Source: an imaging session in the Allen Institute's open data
# Motor cortex when the water is free: a neuron that need not learn, and drinking responses that come sooner

This mouse was meant to earn water by driving one neuron in its motor cortex. It collected 257 rewards in 261 trials, which looks like mastery. Yet the neuron showed no sign of learning and did not need to learn: noise in its measured brightness was enough to bring the spout every time.

The session therefore shows something else, namely what upper-layer motor cortex does over 51 minutes while a mouse drinks until it loses interest. Water set off a sequence. One cell switched on, eight dimmed, and three more peaked as drinking ended. The chosen neuron burst at its highest rate just then, when a burst could only delay the next reward. And as the mouse licked less, the first cell and the late three did not fade. They responded sooner and, in the first second, much more strongly.

## The cells and the task

Layer 2/3 of motor cortex combines input from sensory cortex, thalamus and other frontal areas, and excites the deeper neurons that project to the brainstem and spinal cord. Here 19 hand-picked cells were followed 125 µm below the surface of primary motor cortex, about 19 times a second, in a head-fixed male mouse of four and a half months. Its earlier training is unknown.

The mouse carried the red calcium indicator jRGECO1a under the Thy1 promoter, which labels cortical pyramidal cells (Dana et al., 2018, PLoS One). Brightness is an indirect, delayed measure of firing, and includes light from the surrounding mesh of axons and dendrites, the neuropil. The animal had also been prepared for work on noradrenergic neurons, but none of these traces can be identified as a noradrenergic signal. They are most probably local excitatory neurons, though the smallest could be dendrites.

On each trial a water spout withdrew and a tone sounded. Whenever one cell, the conditioned neuron, was brighter than a threshold, the spout stepped back towards the mouse. Nine steps, about 6 mm, had to be made within 10 s, and a lick then released water. After 2 s for drinking, the task waited until the neuron's signal had been quiet for half a second. The next trial began 1.3 s later.

In published work with this task, the conditioned neuron roughly doubles its response within 40 trials and moves the spout in brief bursts (Daie et al., 2026, bioRxiv preprint). Unless another study is named, all numbers below come from this one session. Percentage changes are relative to a cell's baseline brightness.

## The conditioned neuron did not have to fire

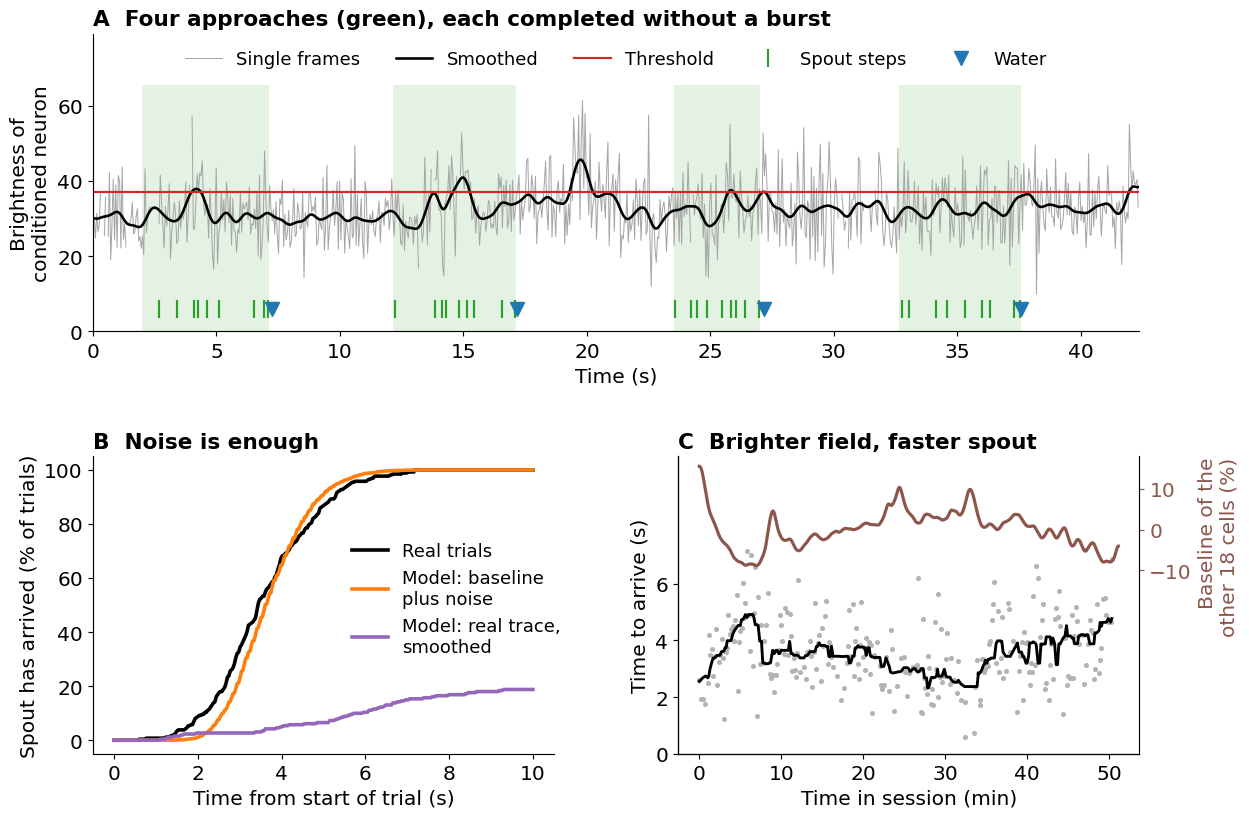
The conditioned neuron was alive and active. It produced 123 clear bursts, meaning rises of more than about 30%, which typically reached 44% and lasted 1.5 s. But the threshold lay only 9% above its usual level, while single frames scattered by 23%. Between bursts, a third of all frames crossed the threshold.

The spout arrived on all 261 trials, after a median of 3.4 s. Only 27 of these approaches contained a burst, and only 6% of steps were taken during one. A burst did help, shortening the approach from 3.6 to 2.3 s, but it was never necessary.

A model of the spout's control rule shows why. Given the neuron's real trace, it reproduced arrival times trial by trial (rank correlation 0.90, against at most 0.44 for any other cell). Given only the neuron's slow baseline plus random noise, it still succeeded on every trial, in a median of 3.6 s. Given the real trace with the fast flicker smoothed away, it succeeded on 19%. Small, unresolved spikes may have contributed to the real approaches, but the outcome does not require them.

The neuron's activity did not grow. During the approach it averaged 6.9% above a running baseline in the first 50 trials and 6.9% in the last 50. It burst 48, 36 and 39 times in successive thirds of the session. A plausible reason is that reinforcement needs a difference in outcome, and here a burst earned the same drop as silence, only about a second sooner. One session cannot show that this neuron would have learned under a stricter rule.

## A slow change across the field set the pace

Arrival times did wander, lengthening over the first seven minutes, shortening until about minute 33 and lengthening again. The middle stretch alone could pass for a learning curve. It followed a slow change in brightness that the conditioned neuron shared with the other 18 cells (correlation 0.81). Their baseline began 16% above its session mean, fell to 9% below within seven minutes, and later rose in swells lasting a minute or two.

These other cells had no control over the spout, yet their baseline predicted its arrival time (rank correlation −0.46, beyond any time-shifted comparison). The approach took 4.2 s in the dimmest quarter of trials and 2.7 s in the brightest. The mouse gained nothing by this, because a brighter neuron was also slower to meet the requirement for quiet. The median wait for quiet rose from 1.3 to 4.4 s.

Slow displacement of the brain accounted for about a quarter of the variation in this shared baseline. The rest could reflect arousal, neuropil activity or blood flow. Changes in blood vessels can alter even an activity-independent fluorescent protein by amounts comparable to real signals (Yogesh et al., 2025, eLife), so the swells need not be firing at all.

## Water switches on one cell far more than dry licks do

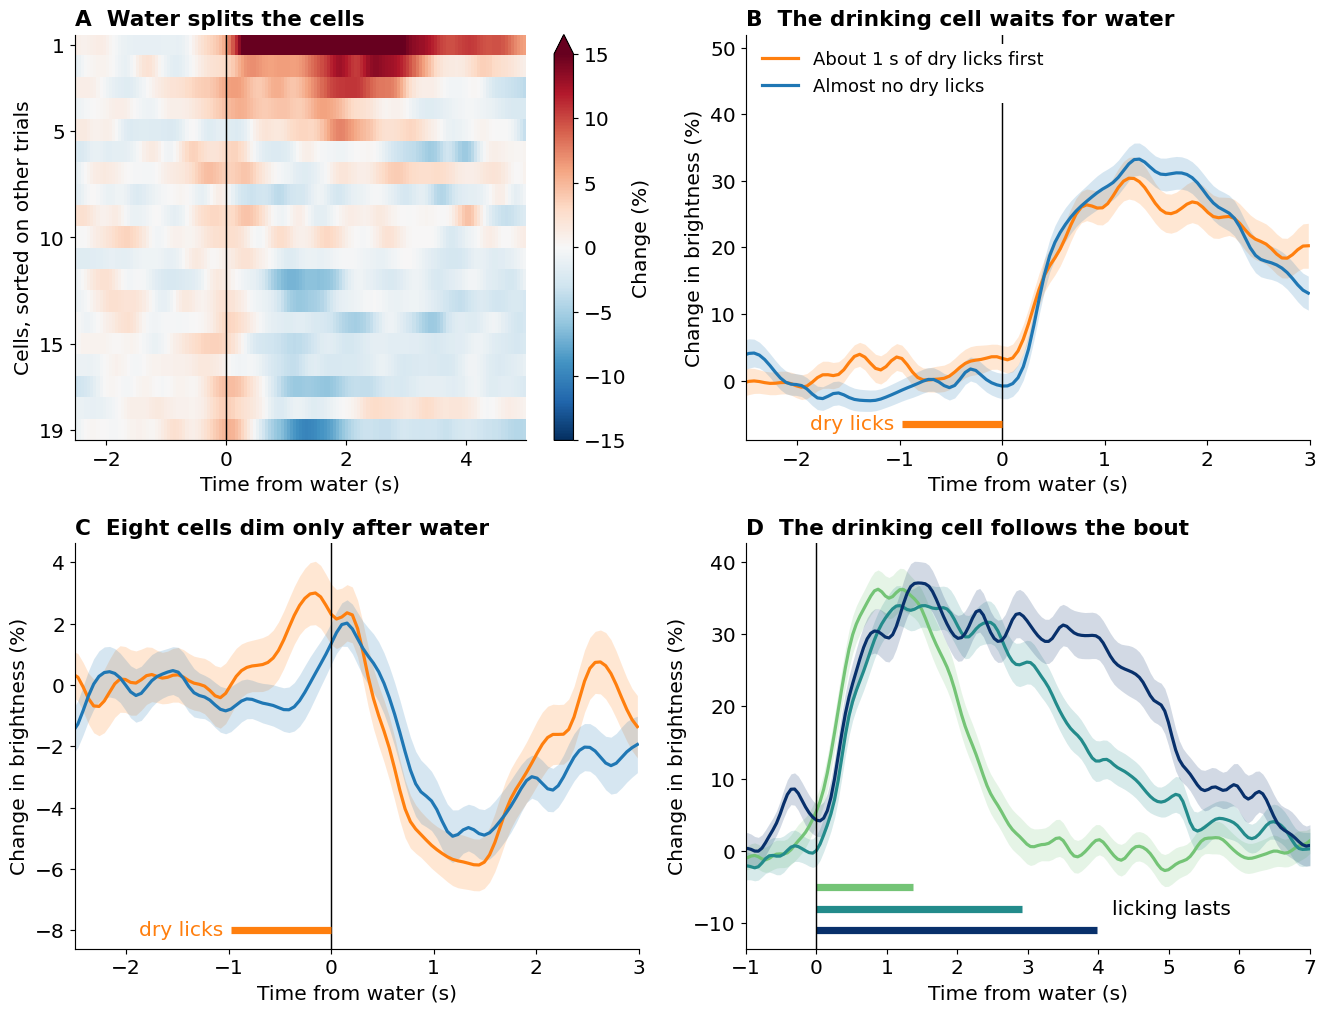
The strongest task signal came with drinking. Around a second after water, 13 of the 19 cells differed from their level during the approach by more than chance: five were brighter and eight dimmer. One stood far above the rest. This drinking cell brightened by 35% on average, five times as much as the next cell, and rose on 97% of rewards.

The mouse often began licking the spout before it had fully arrived, which separates licking from drinking. On 54 trials, mostly in the session's first half, these dry licks went on for about a second. By their end the drinking cell had changed by only 3.5 ± 2.4% (mean and standard error). Once water came, it rose by 27 ± 2.5%. It reached half its peak 0.4 s after water, whether the mouse had been licking for a second or had only just begun.

For most of the session, water determined when the cell started, and the animal's behaviour determined when it stopped. For licking bouts of 1.4, 2.9 and 4.0 s, the signal fell to half at 2.2, 3.8 and 5.0 s. That steady lag of about a second is partly the decay of calcium and indicator.

It would be wrong to call this a pure reward cell. It also rose, by 26%, during 43 later bouts in which the mouse returned to the nearby spout and no new water was given, although some may have remained on the tip. Dry licks before arrival were also slower, about six per second against seven, and had farther to reach. The best guess is that the cell follows a particular kind of mouth activity, lapping at close range, or the sensation that it produces. In rat medial frontal cortex, too, many apparent reward responses are tied to the licking of consumption (Horst and Laubach, 2013, Frontiers in Neuroscience).

## Eight cells dim during drinking

The eight dimming cells lost 3 to 9% of their brightness, 4.4% on average. Cells picked for dimming on half of the trials dimmed by 3.5% on the other half. They too distinguished the two kinds of licking. During dry licks they brightened by about 3%. They reached half their dip about 0.7 s after water, some 0.3 s behind the drinking cell, and recovered later when the bout was longer.

Licking moves the brain, but movement, measured once a second, explains this poorly. The image shifted only about 0.6 µm during drinking. Dry licking shifted it at least as much and caused no dip. The dip was no smaller on the third of trials with the least movement (5.5%) than on the third with the most (3.4%).

A plausible mechanism is that this patch of cortex is engaged while the mouse orients to the approaching spout, then loses that drive, or is inhibited, once rhythmic drinking takes over. Whether eight neurons each fired less is uncertain. A small dip common to many cells could come from their shared neuropil or from widening blood vessels.

## Little foretells the first lick

The cells gave almost no warning that the mouse was about to act. The conditioned neuron cannot be judged here, since its own brightness brought the spout within reach. In the half second before the tongue first touched the spout, only one of the other 18 rose reliably, by 4%. Five had risen by about the moment of contact. Because licks that fell short went undetected, even the earliest of these could be accompanying movement.

The start of a trial drew a clearer response. Six cells, including the drinking cell but not the conditioned neuron, brightened by 2 to 6%, peaking about a quarter of a second after the spout withdrew. The tone followed the withdrawal too closely for their effects to be separated.

This small sample thus mostly followed events. That would fit a task in which the mouse had only to wait for the spout, but 19 noisy cells could easily miss a sparse preparatory population.

## As licking wanes, the drinking cell responds harder

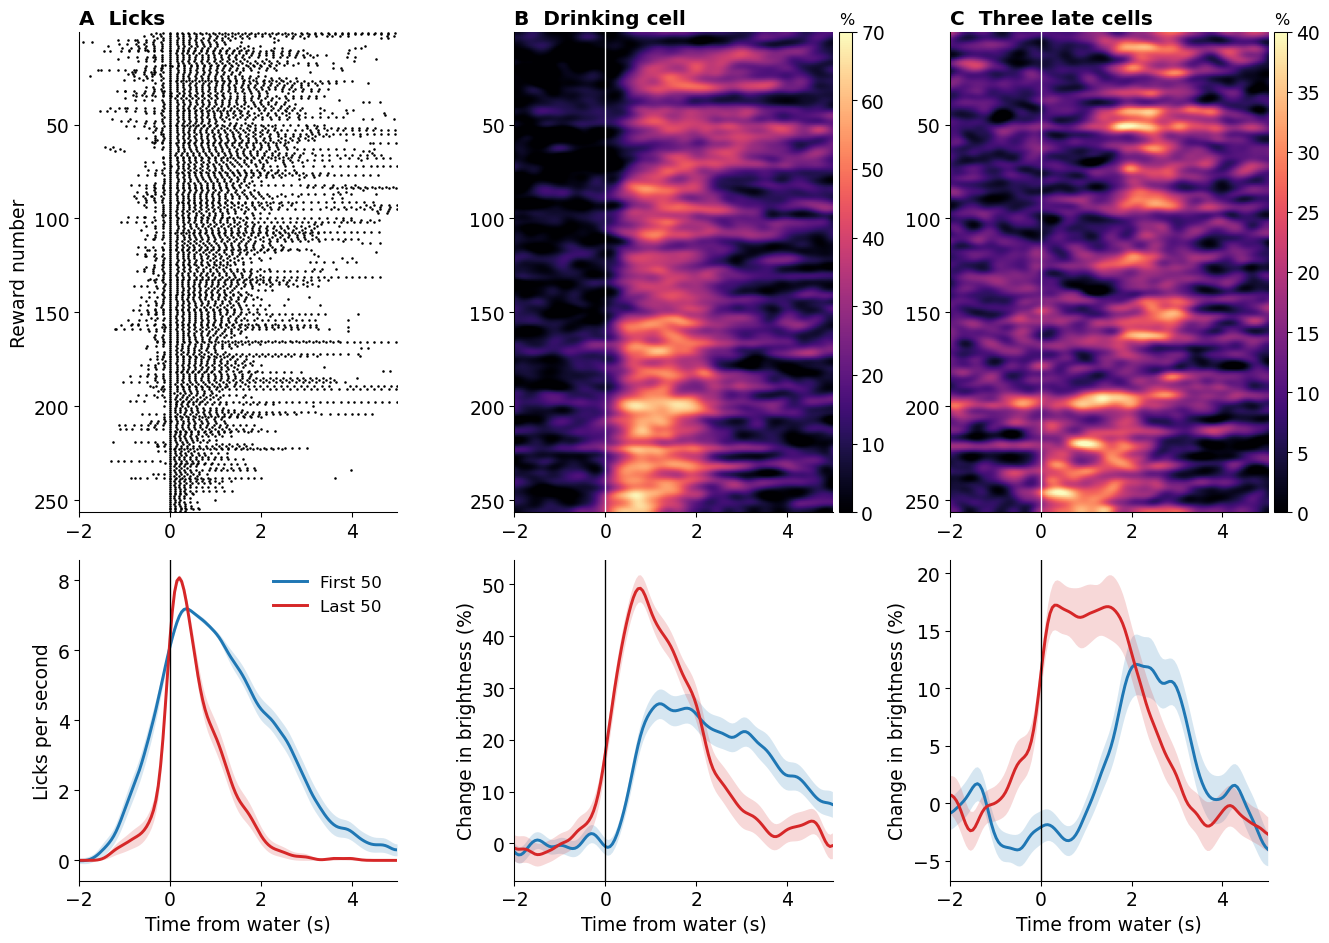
The mouse behaved as though it was becoming sated. Between the first and last 50 rewards, the median drinking bout shrank from 2.8 to 1.0 s, and from 18 licks to 8.5. Licking ahead of the spout's arrival fell from 92% of trials to 28%. The first few licks of a drink also quickened, from 0.14 to 0.11 s apart. All four failed trials came in the last five minutes: the spout arrived and the mouse left it alone.

A cell that reported the value of water, or simply counted licks, should have weakened. The drinking cell did the opposite. Its response from 0.3 to 1.3 s after water grew from 19% to 48%, and the time to half its peak fell from 0.62 to 0.15 s. It barely responded over the first dozen rewards, and without them the starting figure is 25%, but growth continued through the session (rank correlation with trial number 0.50). The response also ended sooner, so that its total over five seconds showed no reliable trend. A low plateau became a tall, early peak. By then the cell no longer waited for water: on the 14 late trials with early licks, it had risen by 20% before the drop came.

The cell was not merely coming into better focus. Its resting brightness fell by 7% while the raw size of its early response roughly doubled. Brain movement during drinking was similar early and late, and the 15 cells outside this cell and the trio described next showed no rise on average.

Nor did shorter bouts alone explain it. Among bouts of similar length, 1.7 to 3.3 s, the response still grew from 22% in the first third of the session to 41% in the last. Among neighbouring trials, its size was unrelated to bout length or to the time since the previous drink.

One guess is that a less thirsty mouse handles each drop differently, with more jaw movement or earlier swallowing, or leaves water on the tip for the next trial. Another is that falling thirst changes the gain of the input to this cell. Thirst was not measured, and satiety, fatigue and practice all advance together in a single session.

## Three cells that close a drink come to open it too

For most of the session, three other cells responded late, peaking 2 to 2.5 s after water. They were partly tied to the end of drinking. In the 0.7 s after the last lick they were 3 percentage points brighter than time since water alone would predict, well beyond chance for the trio but clearly so for only one member. Their peak came at 2.0 s for bouts of 1.4 s and at 2.8 s for bouts of 2.9 s. It moved no later for still longer bouts, so they are not a strict stop signal. They may follow something that usually accompanies stopping, such as finishing the drop.

Their timing held steady for the first 150 rewards, with the rise reaching half height about 1.7 s after water. By the last 50 rewards it reached half height at the moment of water itself. Their response from 0.3 to 1.3 s went from −2% to +17%. They kept their late activity, staying bright until about a second after the last lick, and added a response at the start. Shorter bouts do not account for it: among bouts of about 1.4 s, the first half second brought a rise of 19% in the last 50 rewards and 2% before them.

The new rise is too early to be a reaction to the new drop. It appeared as the first licks quickened, and among the last 50 rewards it was larger when they were faster (rank correlation 0.44). This suggests that the mouse was coming to the spout in a different way, perhaps already making the movements with which it used to finish. Cerebellar Purkinje cells are known to ramp before licking bouts begin and end (Gaffield et al., 2022, eLife), and cerebellar output reaches motor cortex through the thalamus. That is one possible source of the signal, but nothing here tests it.

## The conditioned neuron bursts most as drinking ends

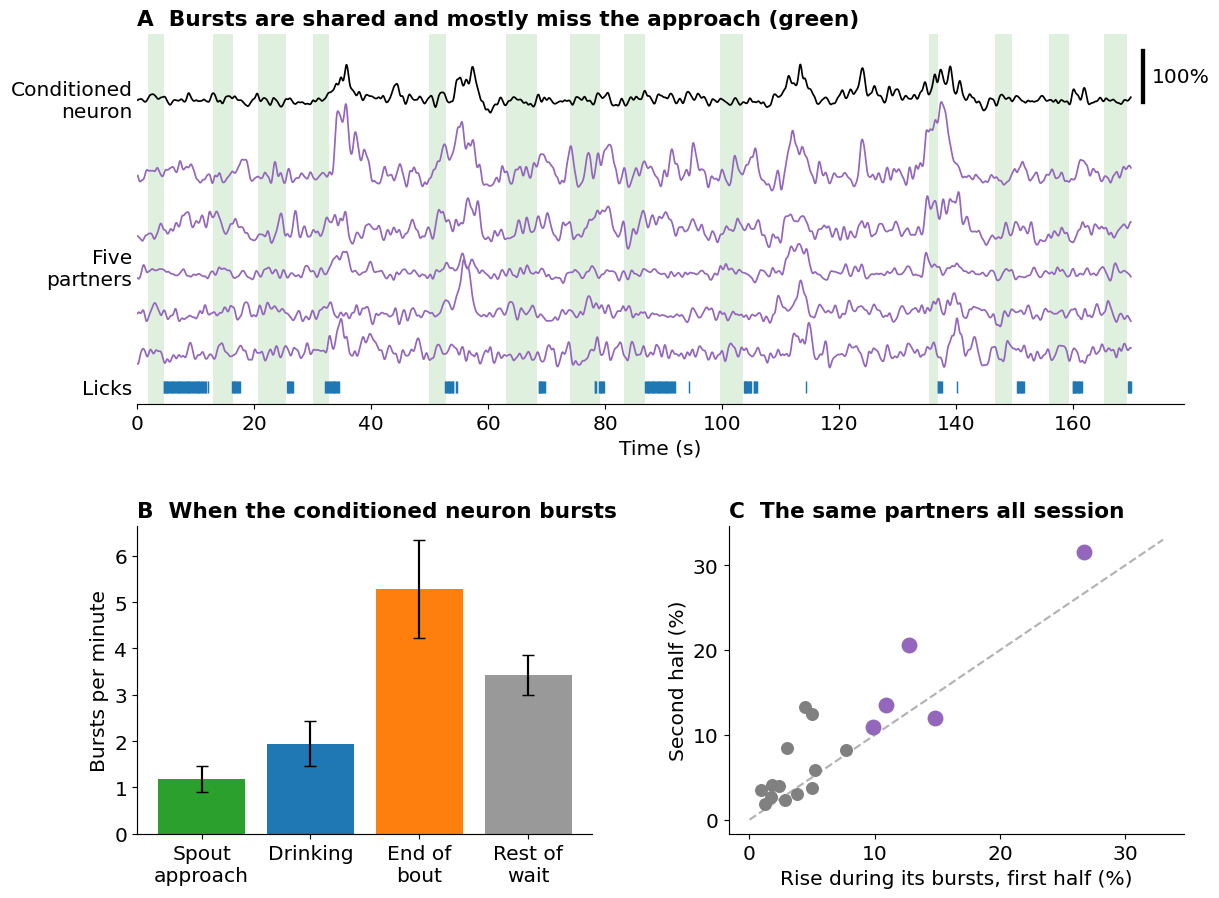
Although it did not learn, the conditioned neuron had a timing of its own. It burst 1.9 times a minute during drinking and 5.3 times a minute around the end of a bout, a difference unlikely to be chance (p = 0.002), though only one bout in ten ended this way. The rate was 3.4 during the rest of the wait and only 1.2 during the approach. Those last two figures are partly made by the task, since bursts prolong the wait and trials begin only after quiet.

This timing was costly. On the 33 trials in which a burst coincided with the end of the drinking period, the median wait for quiet was 5.2 s, against 1.7 s otherwise. A burst at that moment cost more than the 1.3 s that a burst during the approach saved.

The bursts were usually shared. On average all the other cells brightened with them, five partners by 10 to 29% and the remaining 13 by less than 9%, a gradient rather than a closed group. Two of the five were among the three late cells. The pattern was similar in both halves of the session (correlation 0.90, or 0.7 without the strongest partner), although the drinking cell and the third late cell joined in the second. The partners seem to be separate cells, since even allowing for noise none correlated with the neuron above 0.6. Their positions were not available, so whether they were neighbours is unknown.

The bursts came in clusters, with about half following another within 10 s, where random timing would give a third. The brain moved slightly more around them, 0.55 against 0.47 µm from one second to the next. Displacement explained less than a tenth of any cell's variance and left the partner pattern intact, but it hints that the mouse was moving. One guess is that these cells share an input related to shifting posture, moving a forelimb or grooming, which a mouse may do after a drink. Its body movements were not available to check this.

## What this session adds

In this mouse, near-perfect performance needed no control of the conditioned neuron, and slow changes in performance followed the brightness of the whole field. The neuron kept its partners and burst mostly between trials.

The large changes in activity occurred in cells that had no control over reward. One roughly doubled its early response to water, and three began to respond about 1.7 s sooner, all within an hour. Changes of that size could easily be credited to learning in a task like this. Here they accompanied an animal that was licking more briefly and faster, which makes its changing state and manner of drinking the first explanations to test.

